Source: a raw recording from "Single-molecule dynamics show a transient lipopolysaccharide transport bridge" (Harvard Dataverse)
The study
The authors film bacteria (inferred to be live Escherichia coli) with one dye-labelled Lpt subunit (LptA, B, C, D or E). These proteins carry LPS from the inner to the outer membrane. Other recordings vary LptC expression or inhibit LpxC.

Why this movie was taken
It is one of many 0.1 s per frame recordings made for tracking single molecules of each subunit. Cells are untreated, with no recorded stimulus. Yellow to white: LptC, the inner-membrane-anchored subunit (tag and dye unknown), in TIRF, so only the cell side next to the coverslip is lit. Blue: cell bodies from one inverted phase-contrast still taken about 33 s earlier and repeated in every frame; it cannot show change and may be offset. Single panel: 150 frames, 0 to 15.2 s, the start of a 51 s recording. Spot-rich 30.7 µm crop, 0.080 µm per pixel, lightly smoothed, static background subtracted, fixed contrast; brightest objects saturate. No bleach or drift correction. Spots can vanish by bleaching, blinking or leaving the lit zone; some may be dye on the glass.

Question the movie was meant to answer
How do individual labelled LptC molecules behave over time in untreated cells, and do they move or stay in place?

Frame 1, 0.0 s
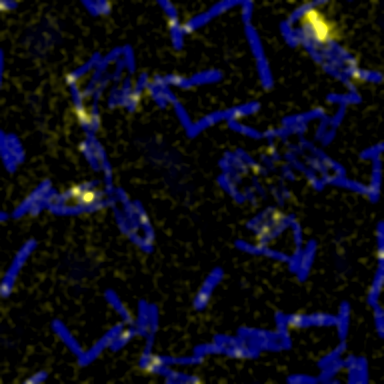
These rod-shaped bacteria, probably *E. coli*, must keep delivering LPS from the inner membrane, where it is made, to the outer leaflet of the outer membrane. From other work, the ATPase LptB2FG extracts LPS and passes it to LptC, which has one membrane-spanning helix and a periplasmic domain. LptC hands it to LptA, whose jellyroll-like folds form a bridge to the LptDE translocon (PMC9972910). An LptC outside a bridge should diffuse in the fluid inner membrane, while one docked into a complete bridge should be held by the far less mobile outer-membrane end, as happens to the inner-membrane protein TolA when a colicin links it to outer-membrane proteins (PMC5852019). Tracking individual LptC molecules therefore tests whether they roam, stay put or switch.

At this instant, labelled LptC appears as sparse, mostly compact spots on or beside single and clustered cells, and many cells show none, as expected if few molecules are labelled or lie in the lit zone. Single-helix proteins in this membrane diffuse at about 0.1 to 0.4 µm²/s in other work (PMC4276291), or 0.2 to 0.4 µm per exposure. That is less than a spot's width of about 0.5 µm, so compactness does not show that LptC is held. One large saturated patch probably holds many dyes, perhaps in an aggregate or damaged cell, so I would not read it as single LptC. The bright signal in the oval group is already two spots.

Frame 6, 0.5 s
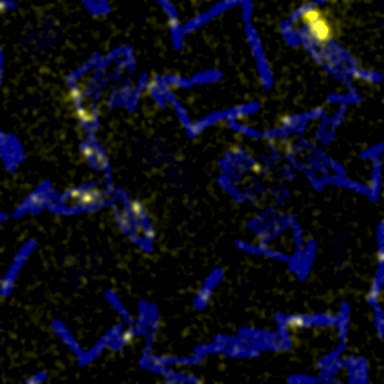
Over this half second LptC behaves heterogeneously, as expected if some molecules roam the inner membrane while others are held. Several spots stay put within about a spot width: one in the loose central cluster dims and recovers without moving, and another persists on a cell in the chain near the bottom. That confinement would fit LptC docked in a bridge. Dye stuck under a cell would also stay still, though the bare glass between cells shows no spots this bright, and half a second is too short to separate slow from held.

Elsewhere LptC moves. On the wedge-shaped group beside the oval group, one spot advances about 0.6 µm along the cells from 0.2 to 0.5 s, seen at intermediate places in every exposure, which is what a diffusing inner-membrane protein should do. In the group adjoining the oval group's other end, an apparent advance of about 1.2 µm along the cell edge is weaker evidence: the first spot fades at 0.3 s and a much brighter one stands farther along at 0.5 s, so two molecules are at least as likely. Losses in other clusters could be bleaching, blinking or movement around the cell.

The patch in the oval group repeatedly resolves into two or three changing spots, so it probably holds a few LptC molecules; the brightest patch still looks fixed.

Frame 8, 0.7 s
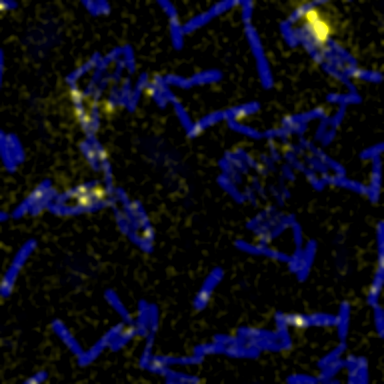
LptC again shows both held and changeable behaviour, now side by side within neighbouring cells. In the oval cell group, two bright spots at 0.6 s become three by 0.7 s, the third about 1.3 µm from each of the others. It stands close to a place that was already faintly lit at 0.5 s, so an LptC molecule there probably unblinked or came nearer the glass. It need not have travelled from either neighbour.

In the adjoining group, one bright spot falls to a faint trace within a single exposure while its companion near the cell end stays put. That independence argues against drift or focus change and fits one LptC bleaching, blinking or diffusing away.

On the wedge-shaped group, LptC keeps gliding the same way, by another 0.2 to 0.3 µm, so its motion now spans five exposures. On the chain near the bottom, LptC sharpens from an elongated smear to a compact spot, shifting by less than about a spot width. This is consistent with bridge-like confinement, but a few frames cannot show that it is docked.

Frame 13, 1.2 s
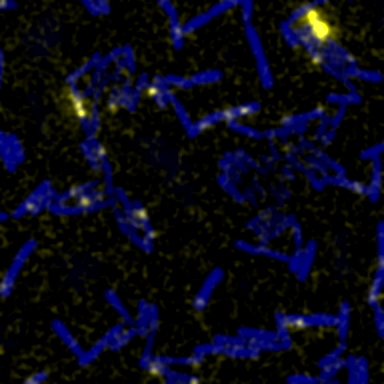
Several LptC molecules keep holding their places while others travel. In the oval cell group, the three spots fall to one: the signal nearest the group's tip brightens at 0.8 s, then vanishes between 0.9 and 1.0 s, while a companion stays within about a spot width throughout. The abrupt loss looks like bleaching or blinking, though escape from the lit zone is possible; the survivor fits LptC held in a bridge, or dye on glass.

On a bent rod pair away from the clusters, LptC moves about 0.6 µm along the cell in half a second through small steps, with no neighbour to confuse it. That is the cleanest sign yet of diffusion in the inner membrane. In the adjoining group, a second LptC signal appears at 1.2 s roughly 1.7 µm from the cell-end spot. That spot dims but remains, so this is probably a different molecule, not a jump.

Along the edge of the upper cluster, the brightest signal travels about 1.5 µm toward the next group, in steps of 0.2 to 0.6 µm with a position visible in every exposure. One fast LptC could do this, near the upper end of rates measured for single-helix proteins (PMC4276291), but other spots lay ahead on the same path, so a handover between molecules remains possible. The LptC signal on the bottom chain fluctuates but stays local.

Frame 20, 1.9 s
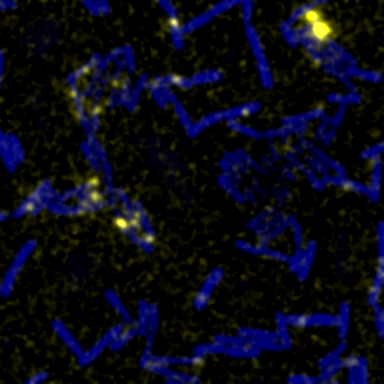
Individual LptC molecules show different lifetimes and mobilities. One stays within about a spot width on the wedge-shaped group beside the oval group throughout, as does another near the end of the bent cell chain, so both fit bridge-held LptC or dye on glass.

In the oval group, the survivor's hold ends: its signal fades at 1.3 s, returns broadened and is gone by 1.6 s. Two later spots settle about 0.8 and 1.7 µm away, so either LptC moved off or other molecules entered the lit zone; the farther one would need unusually fast diffusion.

In the adjoining group, a new LptC spot at 1.6 s brightens to 1.9 s while shifting by only about a spot width. This could be LptC approaching the coverslip, though dye fluctuation or a second molecule would also do it.

Beside the upper cluster, an apparent 2 µm jump is not one molecule: two spots coexist from 1.6 s, then only the farther remains.

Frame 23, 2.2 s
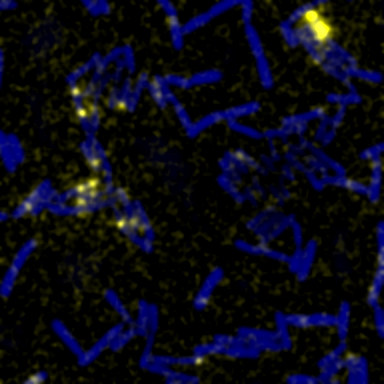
LptC keeps switching between apparently held and mobile behaviour, with molecules gained as well as lost. At the lower tip of the upper cluster, two compact LptC spots stand out at 2.0 s where signal was weak at 1.9 s. One stays within about a spot width to 2.2 s, while its neighbour, barely 1 µm away, holds for two exposures and then dims by about half. Appearance followed by fixity is what bridge capture would look like, but brightening without a visible approach fits unblinking or entry into the lit zone better.

In the oval group, LptC newly visible at 2.0 s appears as two maxima at 2.1 s, and by 2.2 s the brighter one lies roughly 0.8 µm from the start. Either one LptC diffused in the inner membrane, perhaps moving mid-exposure, or two molecules overlapped in time.

In the adjoining group, the brightest LptC dims without moving, so partial bleaching or dye fluctuation is likelier than lateral diffusion, while the spot near the cell end fades at 2.0 s and is nearly gone by 2.1 s.

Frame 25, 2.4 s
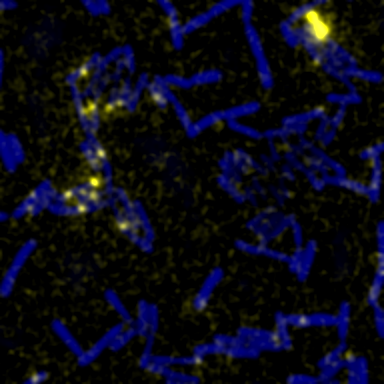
LptC shows little clear long-range travel over these two exposures; several apparent jumps look more like one molecule dimming while another brightens. In the narrow cell group between the upper cluster and the oval group, the lower spot is still present at 2.3 s when a fainter one appears about 0.9 µm away, and by 2.4 s their brightness has reversed. A similar exchange occurs at the upper cluster's lower edge. Blinking, bleaching or movement into and out of the lit zone could explain both.

In the oval group, one LptC signal appears to shift about 0.7 µm by 2.3 s and then holds for one exposure, consistent with diffusion followed by slowing, though substitution is possible. The bright spot on its upper edge stays local, as does the dimming spot on the wedge-shaped group, so bridge-held LptC remains possible.

At the upper cluster's lower tip, the compact LptC that I compared with bridge capture persists to 2.3 s but largely fades by 2.4 s. Because a weaker neighbour was already visible at 2.2 s, this need not mean release.

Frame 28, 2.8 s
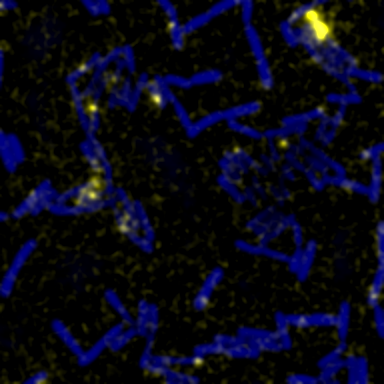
LptC shows several clear dwells this time, and some of them end. At the upper cluster's lower tip, a broad patch at 2.4 s separates into two spots by 2.6 s; one is then lost, while the other stays within about a spot width and becomes compact by 2.8 s. In the adjacent group, LptC brightens without moving. Both fit bridge-held LptC, though glass-bound dye remains possible.

In the oval group, the upper-edge LptC holds until 2.7 s, then dims by about a third at 2.8 s without leaving its place, while a neighbour just below persists. That is more like a fluctuating or partly bleached dye than release into the membrane. The wedge-group spot also weakens at 2.8 s after its long dwell.

In the narrow group, two LptC spots coexist at 2.6 s, supporting separate molecules rather than one jumping; they blur together at 2.7 s, then fade. In the loose central cluster a bright spot appears abruptly at 2.7 s, with no visible approach path, and has been in place for two exposures.

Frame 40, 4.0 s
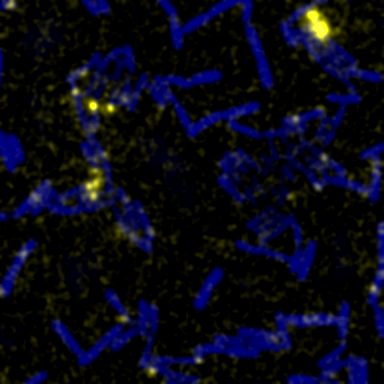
LptC now gives its clearest dwells so far. In the oval cell group two neighbouring spots keep their positions: the lower persists to 4.0 s, the other dims at 3.8 s, and both stay within about a spot width. The upper-edge LptC just above them also keeps its place, peaks at 3.4 to 3.5 s, is gone by 3.6 s and is lit again in the same place at 4.0 s, as a blinking held molecule or a reoccupied site would be. At the upper cluster's lower tip, LptC holds its site in every exposure, dimming and then becoming brightest at 4.0 s; that suggests dye fluctuation or a second molecule arriving rather than lateral movement.

Bridge-docked LptC would behave like this. Dye on glass would too, but no such spot appears on the bare glass between cells. On an isolated rod, LptC stays near one pole from 2.8 to 3.4 s, fades at 3.6 s and disappears by 3.8 s, probably by bleaching or escape.

In the adjacent group, the fixed spot splits into two at 3.0 s and fades by 3.2 s, while LptC about 1.2 µm away brightens. That second spot was already faintly lit while the first remained, so it is a different molecule and not one released and recaptured.

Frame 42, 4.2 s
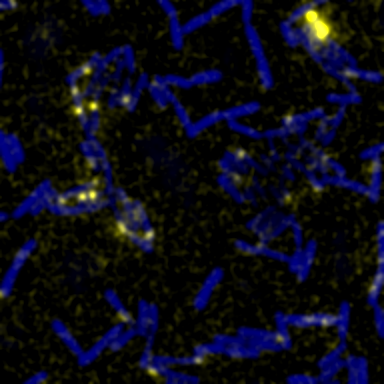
LptC keeps splitting into held and changing populations, even within one cell group. In the oval group, the lower long-dwelling LptC stays within about a spot width to 4.2 s, while the signals above it spread at 4.1 s and largely fade. Beside it, about 0.8 µm away, weaker signal at 4.1 s becomes a bright compact spot by 4.2 s with no shift in place. Dye recovery or approach to the coverslip explains brightening on the spot better than a diffusing LptC slowing down.

At the upper cluster's lower tip, the held LptC dims in place as its neighbour fades by 4.1 s. Weaker signal on its other side then sharpens into a spot at 4.2 s. That site lies about 2.6 µm from the lost neighbour, so a different LptC is likelier than a jump.

In the adjoining group, edge signal brightens with little movement. Its new dwell is too brief to distinguish bridge docking from slow diffusion.

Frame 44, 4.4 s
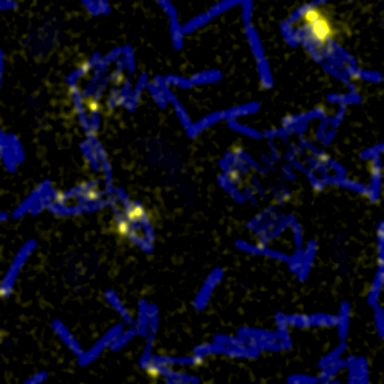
LptC signal brightens suddenly in the adjoining cell group. Faint signal there at 4.2 s gives way to a bright, compact spot at 4.3 s, while a spot near the group's far end loses about half its brightness. The sites are about 2 µm apart, too far for plausible inner-membrane diffusion in one exposure, so these are probably different molecules. The peak roughly triples, more than slowing alone should produce, so unblinking, entry into the lit zone or more than one LptC is likelier than docking. By 4.4 s the signal has two lobes roughly 0.6 µm apart, suggesting a second LptC or a step during the exposure. The nearby edge signal stays put and saturates, extending its dwell.

At the upper cluster's lower tip, the held LptC persists, but the spot that sharpened at 4.2 s has lost over half its brightness by 4.3 s, so that was no lasting capture. In the oval group, one of the close pair fades while its partner dims but stays within about a spot width, favouring bleaching, blinking or escape of one molecule over drift.

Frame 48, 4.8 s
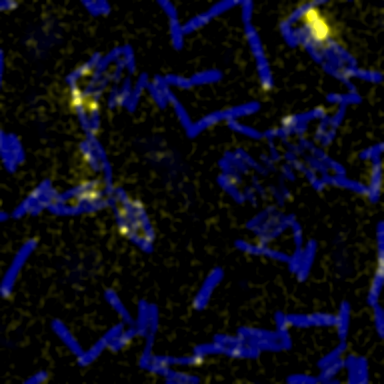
LptC's bright two-lobed signal in the adjoining group proves brief: it becomes a streak by 4.5 s, then weaker, changing maxima. One molecule cannot stand in several places in one exposure, so loss of a bright dye that unmasks dimmer neighbours, or several LptC molecules moving apart, fits better than release of a single LptC. The nearby edge signal fluctuates in brightness yet holds its place, so bridge docking still fits.

Along the upper cluster's side, LptC brightens at 4.5 s and stays put. Signal elongates away from it at 4.7 s, then becomes a second, brighter spot about 0.7 µm away by 4.8 s. Because the first spot and the held LptC at the lower tip both remain, this is probably another molecule becoming visible, not either one moving.

In the oval group, one LptC disappears by 4.5 s while its neighbour's signal broadens into several local maxima, so more than one molecule is likely there. LptC on the bottom chain fades almost in place, favouring dye loss over lateral travel.

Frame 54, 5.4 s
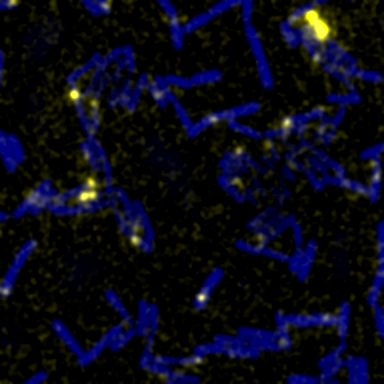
LptC again holds its place in some spots while neighbours come, go and move. In the adjoining group, the long-held edge signal fades by 5.2 s as a spot about 1 µm away brightens at 5.1 s and dwells to 5.4 s. That second spot was already lit at 4.9 and 5.0 s beside a still bright edge signal, so it is a second molecule and not one released and recaptured. Another LptC on the same group's edge stays local from 5.0 to 5.2 s, then vanishes.

At the upper cluster's lower tip, LptC dims at 5.2 s, recovers in place at 5.3 s and weakens again, as a blinking but held molecule would. Along the cluster's side, two spots merge into one compact signal whose centre creeps about 0.5 µm in half a second, mostly by 0.1 to 0.2 µm per exposure. A slowly diffusing LptC would move like this, but unequal dimming of two overlapping molecules could also shift the centre.

In the oval group, broad signal resolves into three spots by 5.4 s, while on the wedge-shaped group LptC brightens at 5.1 s, then drifts about 0.3 µm by 5.3 s while dimming. Neither sequence alone identifies docking or release.

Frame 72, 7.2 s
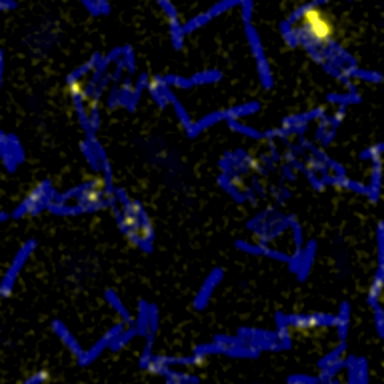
LptC in the oval group gives one of the longest dwells so far. Of the close pair at 5.4 s, the lower is the LptC that has held this site since about 2.4 s, and signal persists within about a spot width of it to 7.2 s while the signal above fades and weakly returns. Nearly five seconds at one site fits bridge docking, though replacement by another molecule there would look the same.

In the adjoining group, LptC near the far end wanders within about 0.7 µm to 6.1 s and is almost gone by 6.3 s. A second spot about 2 µm away was already lit at 6.1 s, so it is another LptC; it brightens at 6.6 s, shifts roughly 0.5 µm, then stays. In the narrow group, LptC makes a similar small shift before vanishing, while the oval-group spot stays put, which argues against drift. On a rod in the bottom chain, LptC glides about 1 µm along the cell between 5.9 and 7.1 s in small steps, a clear case of slow diffusion.

Along the upper cluster's side, signal nearly disappears at 6.3 s, returns as two spots about 1 µm apart, then becomes one, so several molecules share that stretch. On the isolated rod, the polar spot fades almost in place and is gone by 6.0 s, probably by bleaching or escape.

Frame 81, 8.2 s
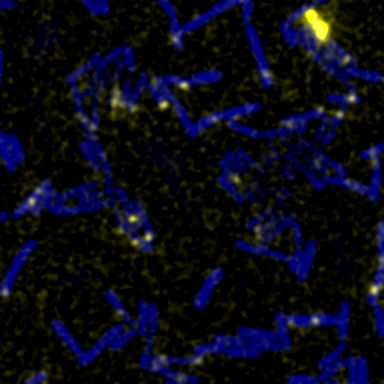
LptC's held state ends in some cells this second and persists in others. In the oval group, the LptC that has kept its site for about five seconds is still compact at 7.6 s, then is gone by 7.8 s and does not return. At the upper cluster's outer corner, LptC loses about a third of its brightness between 7.3 and 7.5 s, dims further in place to 8.0 s and is gone by 8.2 s. Dimming without movement suggests two or more dyes bleaching or fluctuating, though one could have left during an exposure.

In the adjoining group, the central LptC dims at 7.5 and 8.0 s, yet recovers within a spot width each time. A freely diffusing LptC would rarely return so precisely, so a held molecule with a fluctuating dye, or a site reoccupied by others, is likelier.

On the upper cluster's lower edge, LptC appears at 7.5 s and two neighbouring maxima about 0.5 µm apart then alternate in brightness. It is compact at 8.0 s and smeared by 8.2 s, which fits several overlapping molecules better than one released into the membrane.

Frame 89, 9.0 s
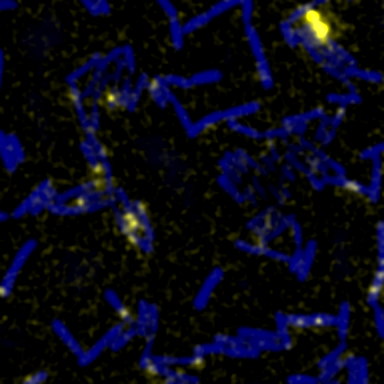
LptC is now crowding into view in the adjoining group, where earlier single dwells had been easier to follow. Its central signal fades at 8.3 s and recovers within a spot width at 8.4 and 8.5 s, as a held molecule might, while the LptC nearest the tip is lost by 8.5 s. By 8.9 s at least four maxima fill the group. One released molecule would not multiply, so several LptC molecules have probably unblinked or entered the lit zone; which of them is the original can no longer be told.

In the narrow group, LptC appears at 8.5 s and keeps its site to 8.9 s, then nearly vanishes. The spots about 1.3 µm and farther along at 9.0 s were already faintly present, so this is not a jump.

Where the upper cluster's tip meets the narrow group, LptC disappears after 8.5 s but returns almost in place at 8.7 to 8.9 s, favouring a blinking, held molecule, or reoccupation of that site. On the lower edge, two spots coexist at 8.6 s, so the signal there comes from at least two neighbouring molecules.

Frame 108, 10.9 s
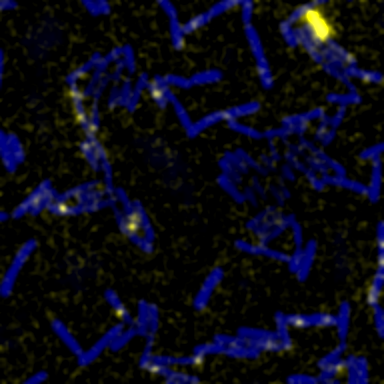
LptC in the adjoining group thins out again, and the crowd leaves a clearer resident behind. The four or more maxima at 9.0 s fall to about two by 10.0 s and one dominant spot from 10.3 s, within a spot width of a site occupied almost throughout. One site can therefore be followed, though blinking and replacement keep the molecule's identity uncertain; bridge docking would fit.

On the upper cluster's lower edge, LptC holds through 9.6 s, dims beside diffuse signal at 10.0 s and is gone by 10.3 s, probably by bleaching or release. Along its side, signal largely disappears at 10.3 s but returns in place by 10.6 s, favouring a blinking held molecule or reoccupation.

In the oval group, LptC on one side fades by 9.9 s, and a spot appears about 1.2 µm away, on the edge toward the wedge-shaped group, at 10.3 s and stays put. A faint spot stands part way for one exposure at 10.2 s, so arrival by diffusion is possible, but a second LptC is at least as likely. In the narrow group, a spot visible from 9.8 s creeps about 0.5 µm along the cell by 10.9 s, slow but not fixed.

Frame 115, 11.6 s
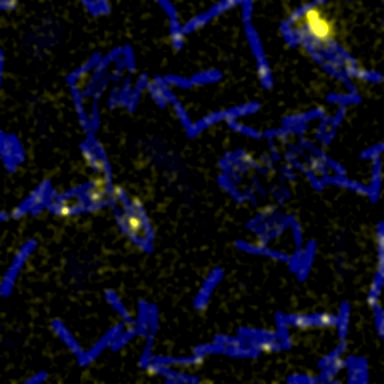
LptC settles into two of the movie's clearest fixed sites after a brief dimming. In the adjoining group, signal splits at 11.0 s and is weak at 11.1 s, then brightens at 11.2 s within a spot width of its earlier place and stays there to 11.6 s. A molecule that left the site would have to return almost exactly, so a held LptC with a fluctuating dye, or a second LptC there, is likelier. On the oval group's edge, LptC also dims at 11.0 and 11.1 s and recovers in place. LptC in the narrow group brightens meanwhile, which argues against a general focus change.

That narrow-group LptC has been in view since before 11.0 s and is moving: it creeps about 0.8 µm along the cell by 11.6 s, through positions 0.1 to 0.3 µm apart, and weakens on the way. A second LptC lies ahead of it from 11.1 s. Slow diffusion within the inner membrane explains this better than a dwell followed by release. Along the upper cluster's side, several spots are mostly gone by 11.1 s. The two bright fixed sites could be bridge-docked LptC; dye stuck beneath the cells would also stay put.

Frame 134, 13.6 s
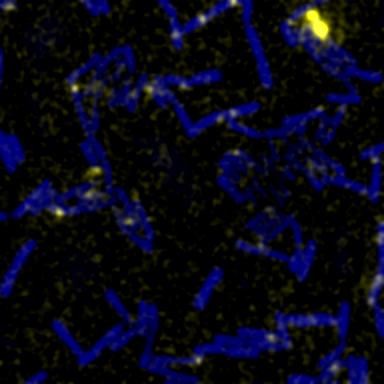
LptC's two fixed sites now part ways. In the adjoining group, the compact signal shifts about 0.5 µm by 11.9 s, becomes several weaker maxima by 12.2 s and has left its place by 12.6 s, with faint spots on either side. Release into the inner membrane could start this, but one molecule cannot fill several sites at once, so other LptC contributes. Weak signal returns about 0.4 µm away at 13.6 s.

On the oval group's edge, LptC stays within a spot width through 13.3 s, a dwell of three seconds since 10.3 s, then shifts about 0.5 µm over two or three exposures by 13.6 s while keeping most of its brightness. That could be undocking, or loss of one dye exposing a neighbour; if it is real movement, simple glass-bound dye becomes less likely.

In the narrow group, the creeping LptC meets the spot ahead of it, brightens by 11.9 s and moves on another 0.5 µm. It disappears by 12.6 s, and LptC reappears at the same end site from 13.0 s and holds there, consistent with blinking or reoccupation. On the bottom chain one spot keeps its place throughout. On the chain's upper rod another fades by 12.8 s just as a spot appears about 0.6 µm away, so a move or a handover is as likely as dye loss.

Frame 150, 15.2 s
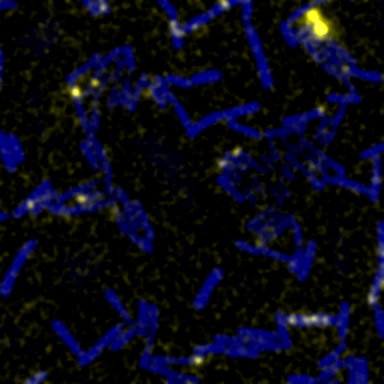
LptC ends the clip still divided between held and changeable signal. At the upper cluster's outer corner it stays within a spot width from 13.6 to 14.7 s, shifts at 14.9 s and remains about 0.4 µm away at 15.2 s. A spot on the bottom chain keeps its place, as it has since 1.9 s, which argues against drift, so the corner shift could be LptC released and recaptured, or one dye giving way to another nearby.

In the oval group, one bright LptC creeps about 0.8 µm along the cells between 13.8 and 14.8 s, at most about 0.25 µm per exposure, as slow diffusion would look. In the narrow group, LptC holds until 14.1 s, is gone by 14.4 s and briefly reappears about 0.5 µm away at 14.8 to 15.0 s, with replacement as likely as return.

Along one rod near the bottom, LptC forms a lobed streak roughly 3 µm long at 15.2 s. It is a row of separate molecules and not one in motion: the lobe at one end has held its place since about 12.8 s, and others were lit near the same places earlier.

Overall, LptC shows dwells from under a second to many seconds alongside slow, visible travel, but docking itself is not shown.

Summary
From other work, LptB2FG extracts LPS from the inner membrane and passes it through LptC to the LptA bridge and LptDE. LptC can therefore be free in the membrane or docked in a bridge. Throughout 0 to 15.2 s, sparse labelled LptC showed both long-held and slowly travelling spots. Some dwells lasted seconds: one oval-group site held from 2.4 to 7.7 s, the upper cluster's lower tip from about 2.8 to 7.3 s, the oval group's edge from 10.3 to 13.3 s before shifting about 0.5 µm, and one bottom-chain spot from 1.9 s to the end, within about 0.04 µm. Other LptC moved through intermediate positions: about 1 µm along a bent rod at 0.5 to 1.3 s, 1 µm along a bottom-chain rod at 5.9 to 7.1 s, and 1.1 µm in the narrow group at 9.8 to 11.6 s. Neighbours vanished independently, which argues against drift or focus change. Several apparent micrometre jumps were different molecules, seen together before one faded. With no stimulus, behaviour did not change clearly, but bright spots became about a quarter fewer in the second half, as bleaching would cause. The brightest patch stayed fixed and saturated, so it is not readable as single LptC.

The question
The movie answers this largely: some labelled LptC stays in place for seconds and some moves. Mean squared displacement of isolated spots rises from 0.02 to 0.06 µm² between 0.1 and 0.4 s, about 0.03 µm²/s averaged over held and moving spots and below the 0.1 to 0.4 µm²/s of single-helix proteins in other work (PMC4276291). In another recording of this dataset, the few outer-membrane LptD spots stay flat near 0.005 µm², though some may be on glass. About a third of half-second stretches of isolated LptC are as still as LptD (about a quarter in a second LptC recording), so held and mobile states probably coexist. Runs of a second or more at one site number 50, against 5 to 8 when frame order is shuffled, so most dwells are continuous. Glass-bound dye is not a likely general cause, because no bright spots appear between the cells. Docking is still not shown: slow LptC could sit in LptB2FG without a bridge, and disappearance can mean bleaching, blinking or escape. Dwell times and mobile fractions need bleaching controls and conditions that disrupt bridges.

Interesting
1. LptC signal returns to the same sites after fading (adjoining group, 8.3 to 8.5 s and 11.0 to 11.2 s; upper cluster's side, 10.3 to 10.6 s), and near the oval group's long-held site at about 10 s and from 11.2 s, well after it emptied at 7.7 s. A long-lived bridge might be reoccupied, but blinking is at least as likely for the short gaps. Confidence: moderate for recurrence, low for reoccupation. Test with two-colour LptC and LptD, and measure blinking in fixed cells.

2. Some isolated rods show LptC near a pole repeatedly (one at 0.0, 4.4 and 8.2 s; another through much of 0.5 to 3.6 s and again at 5.0 to 5.9 s). Poles might retain Lpt complexes, or be better lit or more adhesive. Confidence: low, with few cells. Test by mapping positions along many cells, with an unrelated inner-membrane protein as control.

3. Cells differ greatly: the compact clump at the field's left edge shows no clear LptC spot in any of the 150 frames, while the oval group, only about half again as large, shows one or more in nearly every frame except for short gaps. LptC abundance, dye access or contact with the glass could differ. Confidence: high for the difference, low for the cause. Test with total LptC measurement, a label-free strain and a uniform membrane marker.

